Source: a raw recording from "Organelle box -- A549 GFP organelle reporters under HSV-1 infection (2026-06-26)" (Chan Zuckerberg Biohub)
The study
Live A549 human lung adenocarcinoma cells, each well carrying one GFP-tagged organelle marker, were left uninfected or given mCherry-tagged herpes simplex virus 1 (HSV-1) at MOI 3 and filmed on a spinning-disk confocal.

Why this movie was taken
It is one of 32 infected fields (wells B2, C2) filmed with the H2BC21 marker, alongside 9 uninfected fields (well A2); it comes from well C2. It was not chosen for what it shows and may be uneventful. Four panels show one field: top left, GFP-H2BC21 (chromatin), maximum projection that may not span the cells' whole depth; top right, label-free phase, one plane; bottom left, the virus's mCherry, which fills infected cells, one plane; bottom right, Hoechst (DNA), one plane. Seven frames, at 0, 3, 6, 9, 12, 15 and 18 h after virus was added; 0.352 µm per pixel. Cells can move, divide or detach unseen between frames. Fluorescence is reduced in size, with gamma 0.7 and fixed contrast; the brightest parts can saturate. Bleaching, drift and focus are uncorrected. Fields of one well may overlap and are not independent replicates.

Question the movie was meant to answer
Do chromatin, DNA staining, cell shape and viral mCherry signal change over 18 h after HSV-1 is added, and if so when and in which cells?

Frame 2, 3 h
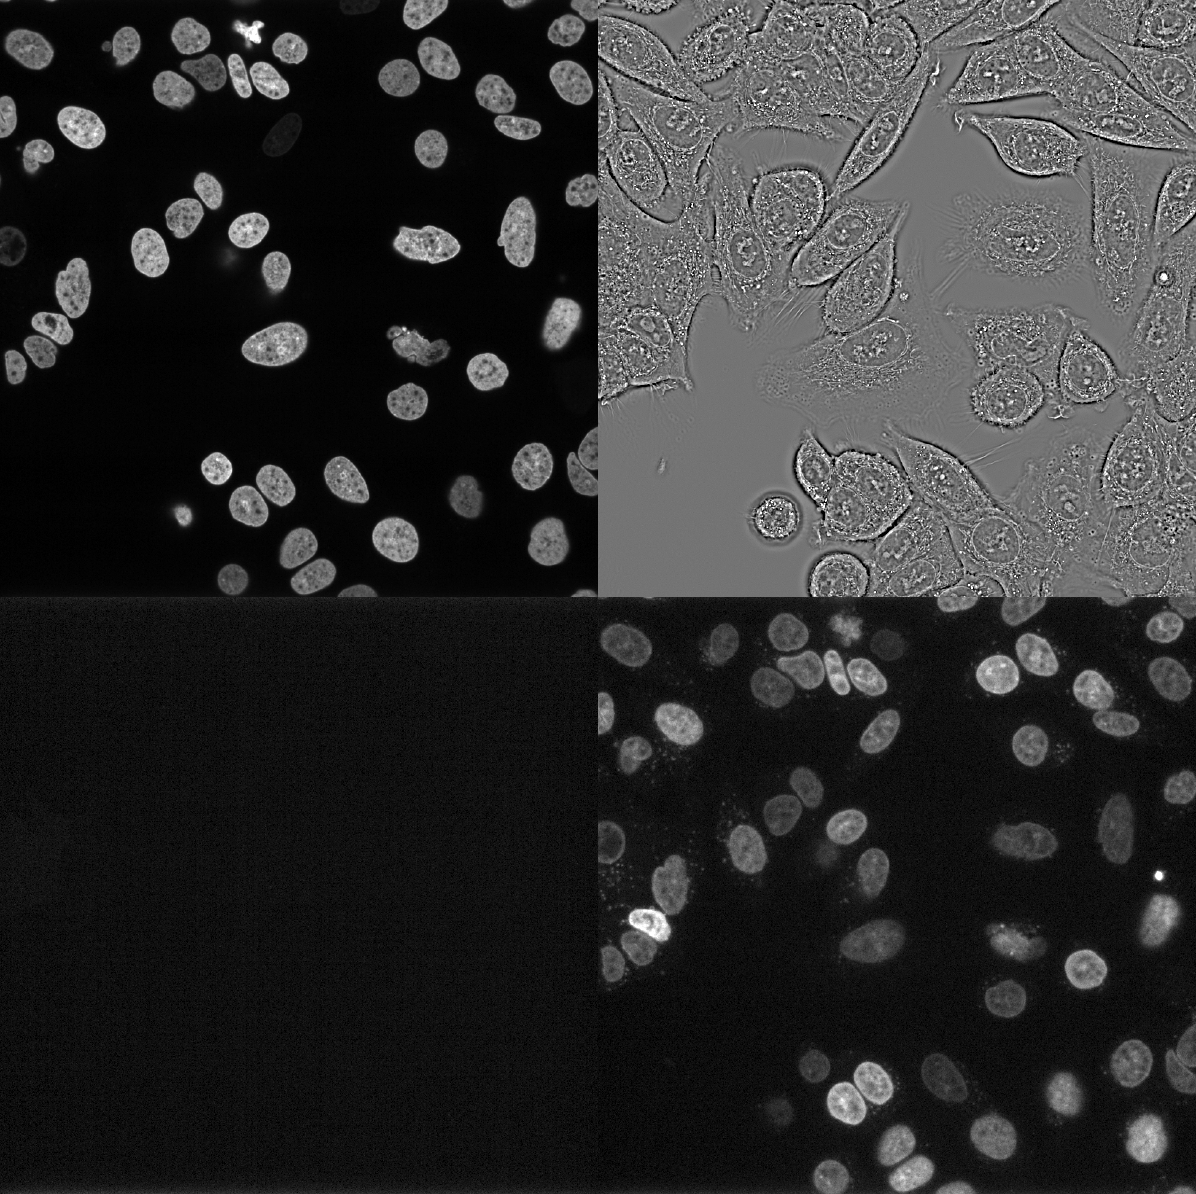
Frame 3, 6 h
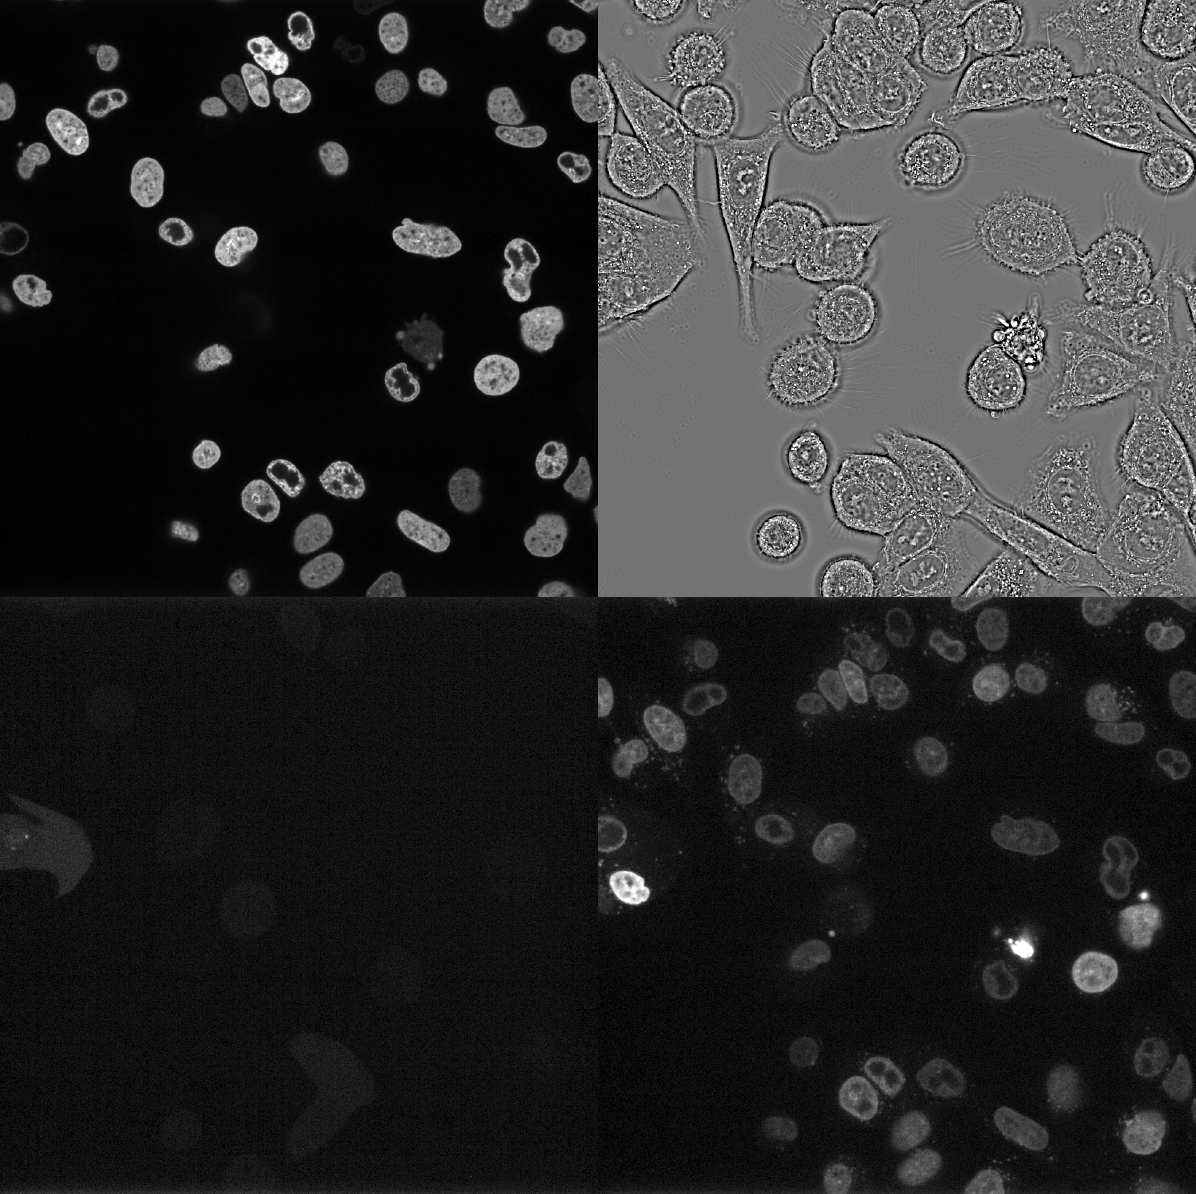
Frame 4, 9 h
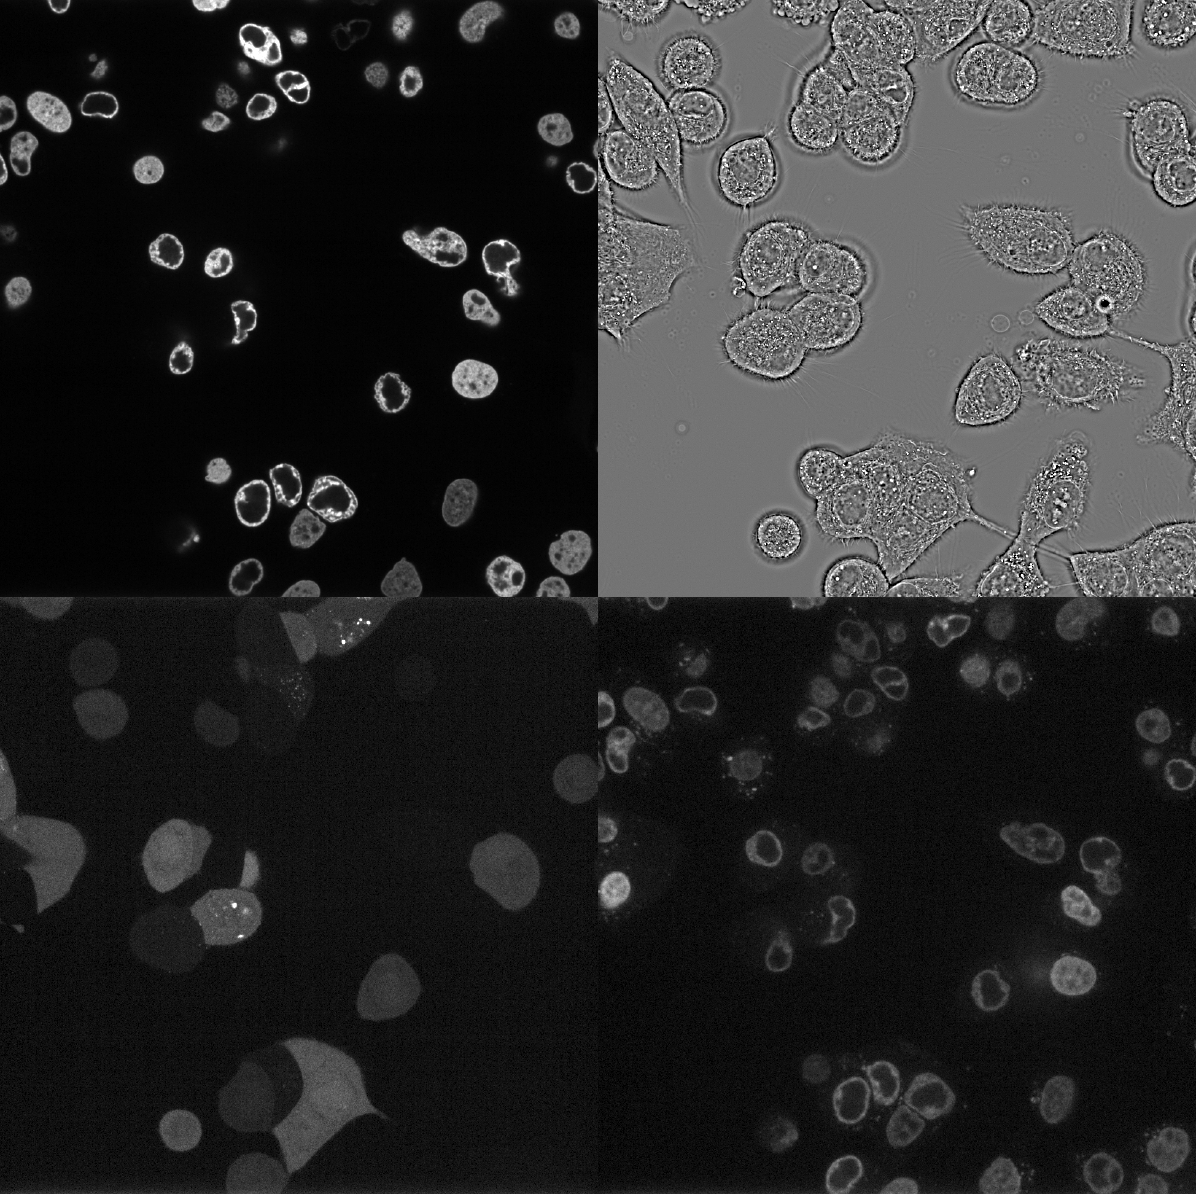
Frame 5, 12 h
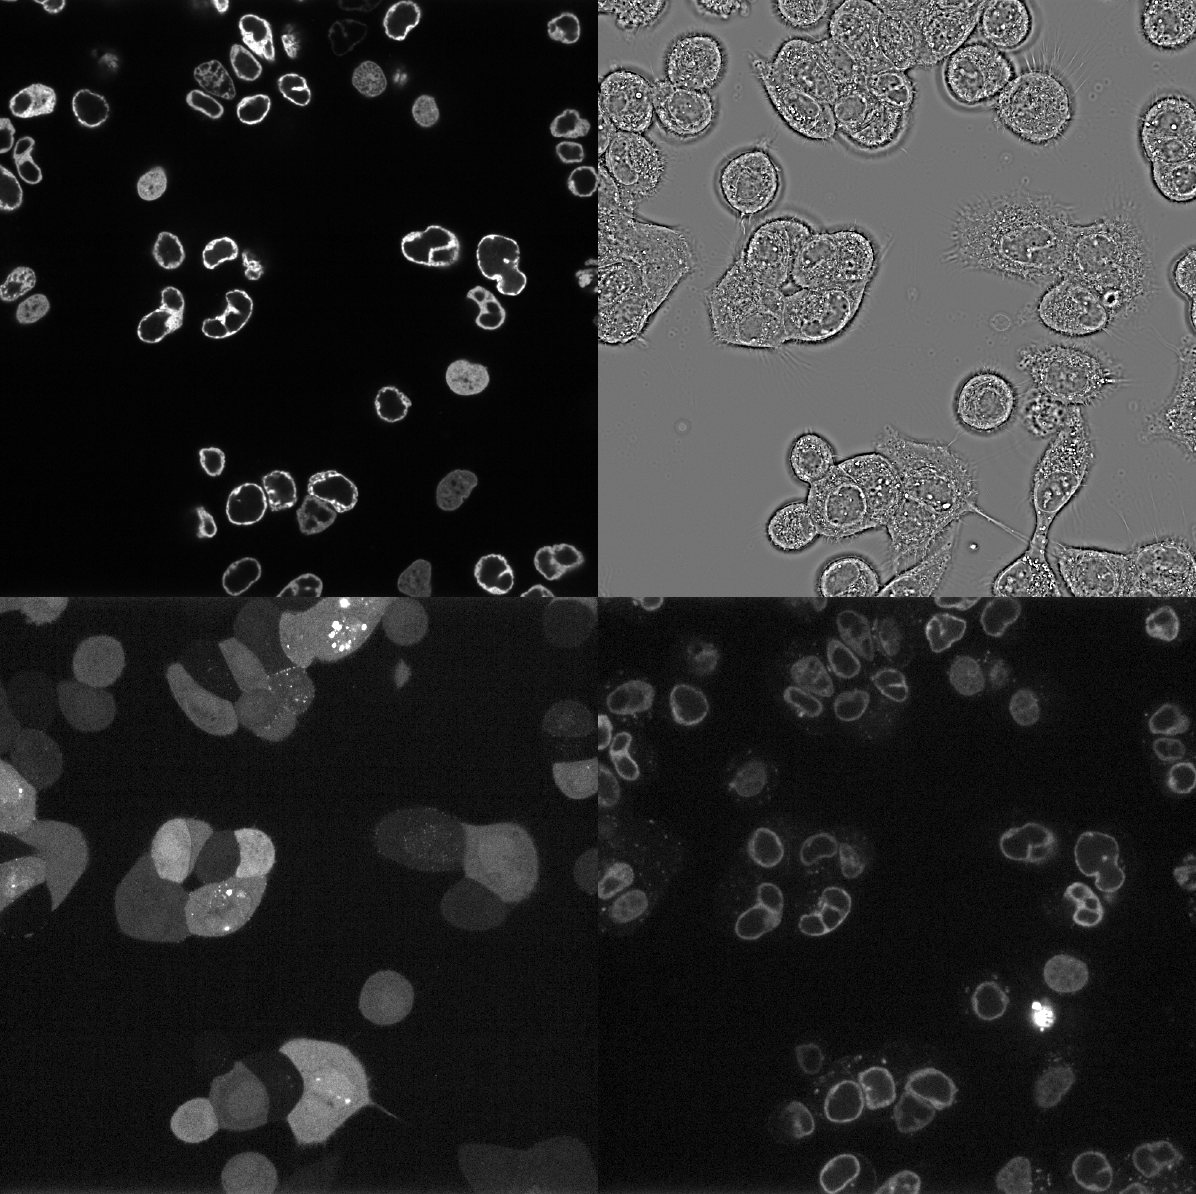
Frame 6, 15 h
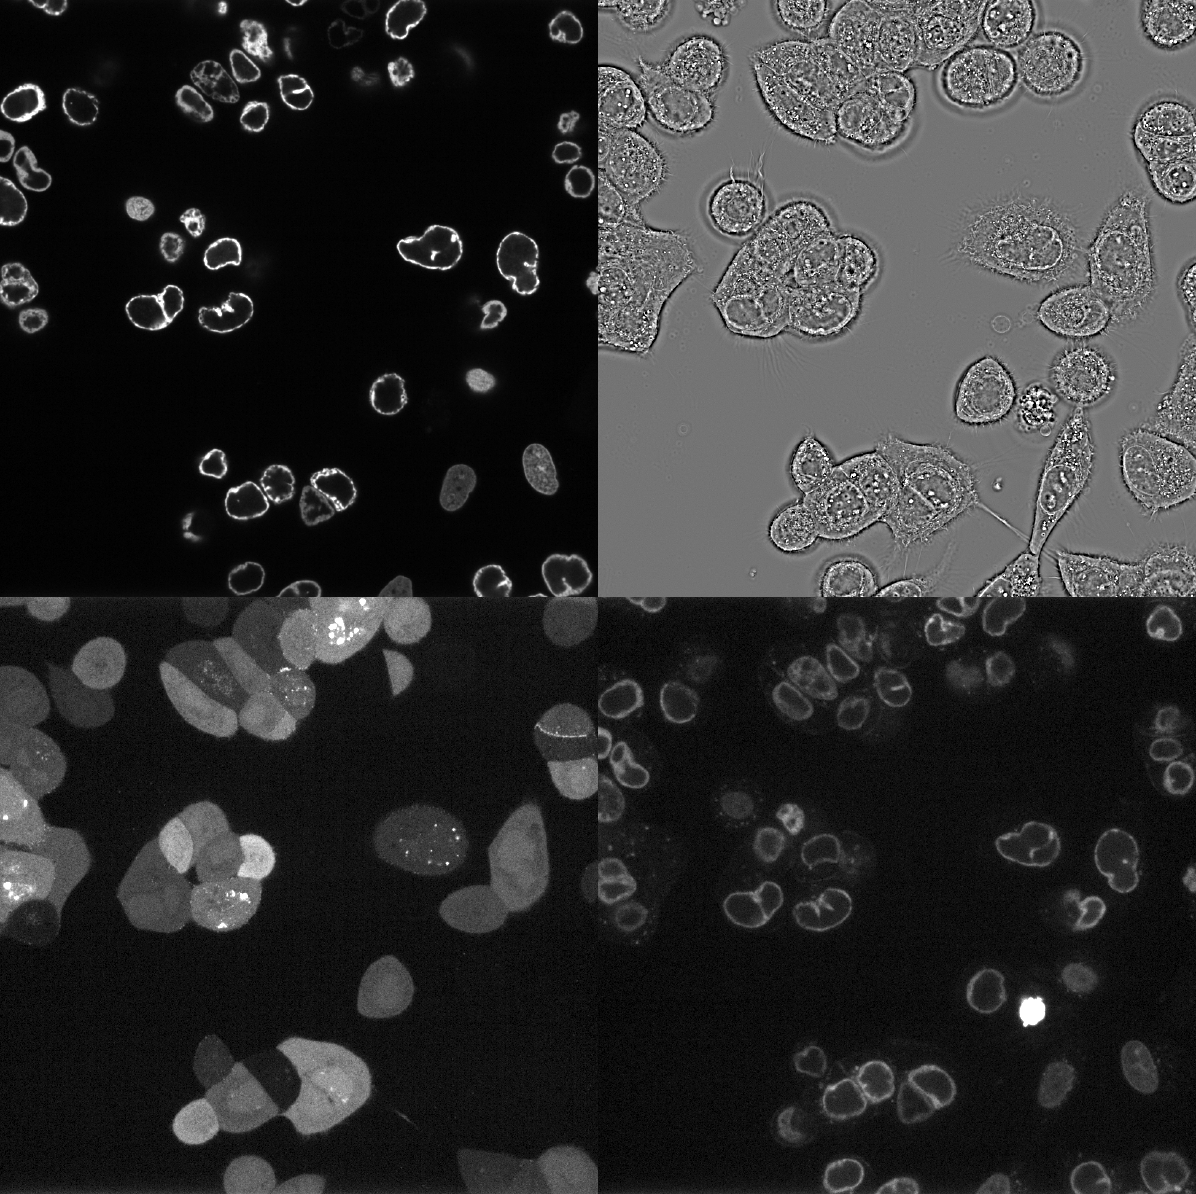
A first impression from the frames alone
Two nuclei that come together and share mCherry differ in H2B level and clear 6-9 h apart. Seen: the apparent pair is separated at 3-6 h and abuts by 9 h. One nucleus is a bright H2B shell by 9 h; its partner is clearly dimmer in H2B, still filled or mottled through 15 h, and a shell at 18 h. The notes read one continuous mCherry cell around both. Established: nuclei that have long shared cytoplasm draw on a common histone pool and usually have similar tagged-histone levels. Inference: the H2B mismatch and the convergence fit two cells that fused recently, or two cells with a hidden boundary, better than one long-standing binucleate cell. If they did fuse, viral proteins in shared cytoplasm did not promptly clear the second nucleus, so each nucleus may depend on its own incoming genomes.

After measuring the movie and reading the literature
Two nuclei, one infected cell, unequal chromatin clearing
Two lung cells infected with herpes simplex virus appear to merge between 3 and 6 hours, yet their nuclei emptied their centres of chromatin at different times, by 9 hours in one and patchily at 12-15 and fully by 18 hours in the other, a lag no longer than that between unrelated nuclei.

HSV-1 replicates in the nucleus and pushes host chromatin to the rim as replication compartments grow (PMC6832731). Do two nuclei in one cytoplasm do this together?

The tests that would settle it, a membrane marker, photobleaching, an mCherry z-stack and labelled genomes, are absent. The timing test that could be run went against a special effect, so the claim is narrow.

Seen: at 3 h the nuclei lie about 29 µm apart with a phase line between their cells. At 6 h mCherry covers both without a sharp step, whereas the same measure finds a step in field B_2_4. Lower/upper mCherry is 0.79-0.92 over five frames against at most 0.17 for a touching neighbour, though some 6 h boxes give only 0.5-0.6. The nuclei abut by 9 h. The first goes from core/rim 0.60 to 0.05 between 6 and 9 h; the second is 0.61 at 9 h, 0.24 and 0.29 with patchy holes at 12 and 15 h, and 0.06 at 18 h. Hoechst gives the same order. Hollow nuclei were absent from 550 uninfected nucleus-frames.

Merging of cells is the best reading (about 80%). In B_2_4 a clear mCherry step at 6 h is gone at 9 h (87 vs 45, then 177 vs 172). In C_2_4 an mCherry cell with a hollow nucleus joins one with a filled nucleus between 6 and 9 h, and the latecomer is still half filled at 18 h. Of 3 candidate mergers, 2 had unequal nuclei; in the third both nuclei were hollow beforehand and it tests nothing. All were chosen by eye, and two come from one well.

The reader's further inferences are weaker. The H2B mismatch existed before clearing and is within the field's ordinary spread. The lag is also ordinary: when one nucleus is hollow by 9 h, an unrelated one is at least one frame later 73% of the time and three frames later 42%. The main pair shows a lag of one to three frames, depending on threshold. Even the C_2_4 latecomer resembles the roughly one fifth of nuclei not hollow by 18 h. Different infection onsets, kept after merging, therefore suffice. That each nucleus depends on its own genomes is possible (about 25%) but untested. Maximum projection can make a hollow nucleus look filled and may exaggerate the lag; one mCherry plane can miss a boundary.

The record is silent. The nearest paper opened reports more than 3 h of onset spread between separate HSV-1-infected cells (PMC5671993), and HSV fusion itself is known (PMC8537622). What remains is two examples of that spread persisting between nuclei that seem to share one cell.

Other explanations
1. Ordinary difference in infection onset carried over from two cells: most likely cause of the lag, about 65%. For: the pooled timing distribution and known onset spread of more than 3 h (PMC5671993). Against: nothing decisive.
2. Nucleus-autonomous clearing that shared viral protein cannot speed up: about 25%. For: 2 of 2 testable events stay unequal, and the C_2_4 nucleus stays above 0.4 for at least 9 h after merging is first seen. Against: 2 events, lag not longer than chance; about 23% of unrelated nuclei would also still be un-hollow at 18 h, and clearing takes hours anyway.
3. One long-standing binucleate cell with separated nuclei: about 10%. For: no step at first visible mCherry. Against: phase line at 3 h, 29 µm spacing, convergence.
4. Two separate or overlapping cells with similar mCherry: about 10%. For: no membrane marker, dimmer lower part. Against: no step at 6 h where the same measure finds one in B_2_4, steady ratio during a roughly 15-fold rise.
5. Sisters joined by an open bridge: a few per cent; no division seen between frames.
6. H2B mismatch as proof of fusion: rejected; within field spread.
7. Focus, projection or display: GFP is a maximum projection, which would hide a hollow, not create one, so a nucleus with chromatin above or below could look falsely filled and enlarge the lag. One-plane Hoechst gives the same order in the main pair, so it is unlikely to be the whole effect. mCherry is one plane and can miss a boundary elsewhere in depth.

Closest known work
Nearest: PMC5671993 (opened passages): HSV-1 expression onset differs by more than 3 h between cells, and replication-compartment size varies. Same timing spread; differs: separate cells, no fusion, no histone marker. What is left as new is only that the difference persists between two nuclei in one shared mCherry area (2 events).
PMC6546242 (opened passages): few genomes start replication per cell, and genomes in one nucleus have different fates although viral proteins may spread between compartments. Differs: within one nucleus.
PMC6832731 (opened passages): live H2B/Hoechst marginalisation as HSV-1 compartments grow. Single nuclei, no fusion.
PMC8537622 (opened passages): HSV syncytia, often up to 10 nuclei; no per-nucleus timing in the passages.
PMC4431828 (opened passages): VZV-infected cells fuse and share proteins; no chromatin clearing.
PMC10535440, PMC13556964 (opened passages): syncytial HSV-1; no nuclear timing found.
PMC7948757 (opened passages): staged HSV-1 reporter; no syncytia in passages.
PMC5378911, PMC8673650 (not opened, abstracts): chromatin marginalisation.

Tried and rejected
Watershed split of touching nuclei failed at 12-18 h (in a check it also drops the second nucleus of the main pair after 9 h); replaced for the pairs by hand-centred discs checked on crops. First C_2_4 coordinates were off the nuclei, discarded. C_2_4 cluster at (175,445): mCherry steps remain and nuclei overlap, not counted. C_2_4 third cell at 12-15 h: hollowing (0.21) before its mCherry rose, still dimmer at 18 h (405 vs 542), not counted. Main left-edge cell (40,300) and the B_2_2 cluster: layering, undecided. H2B ratio as a fusion test: too weak. mCherry dilution at fusion: not testable as expression rises. Population timing as evidence for nuclear autonomy: came out against. That estimate pools nuclei, is not tracked, and ignores cell loss.

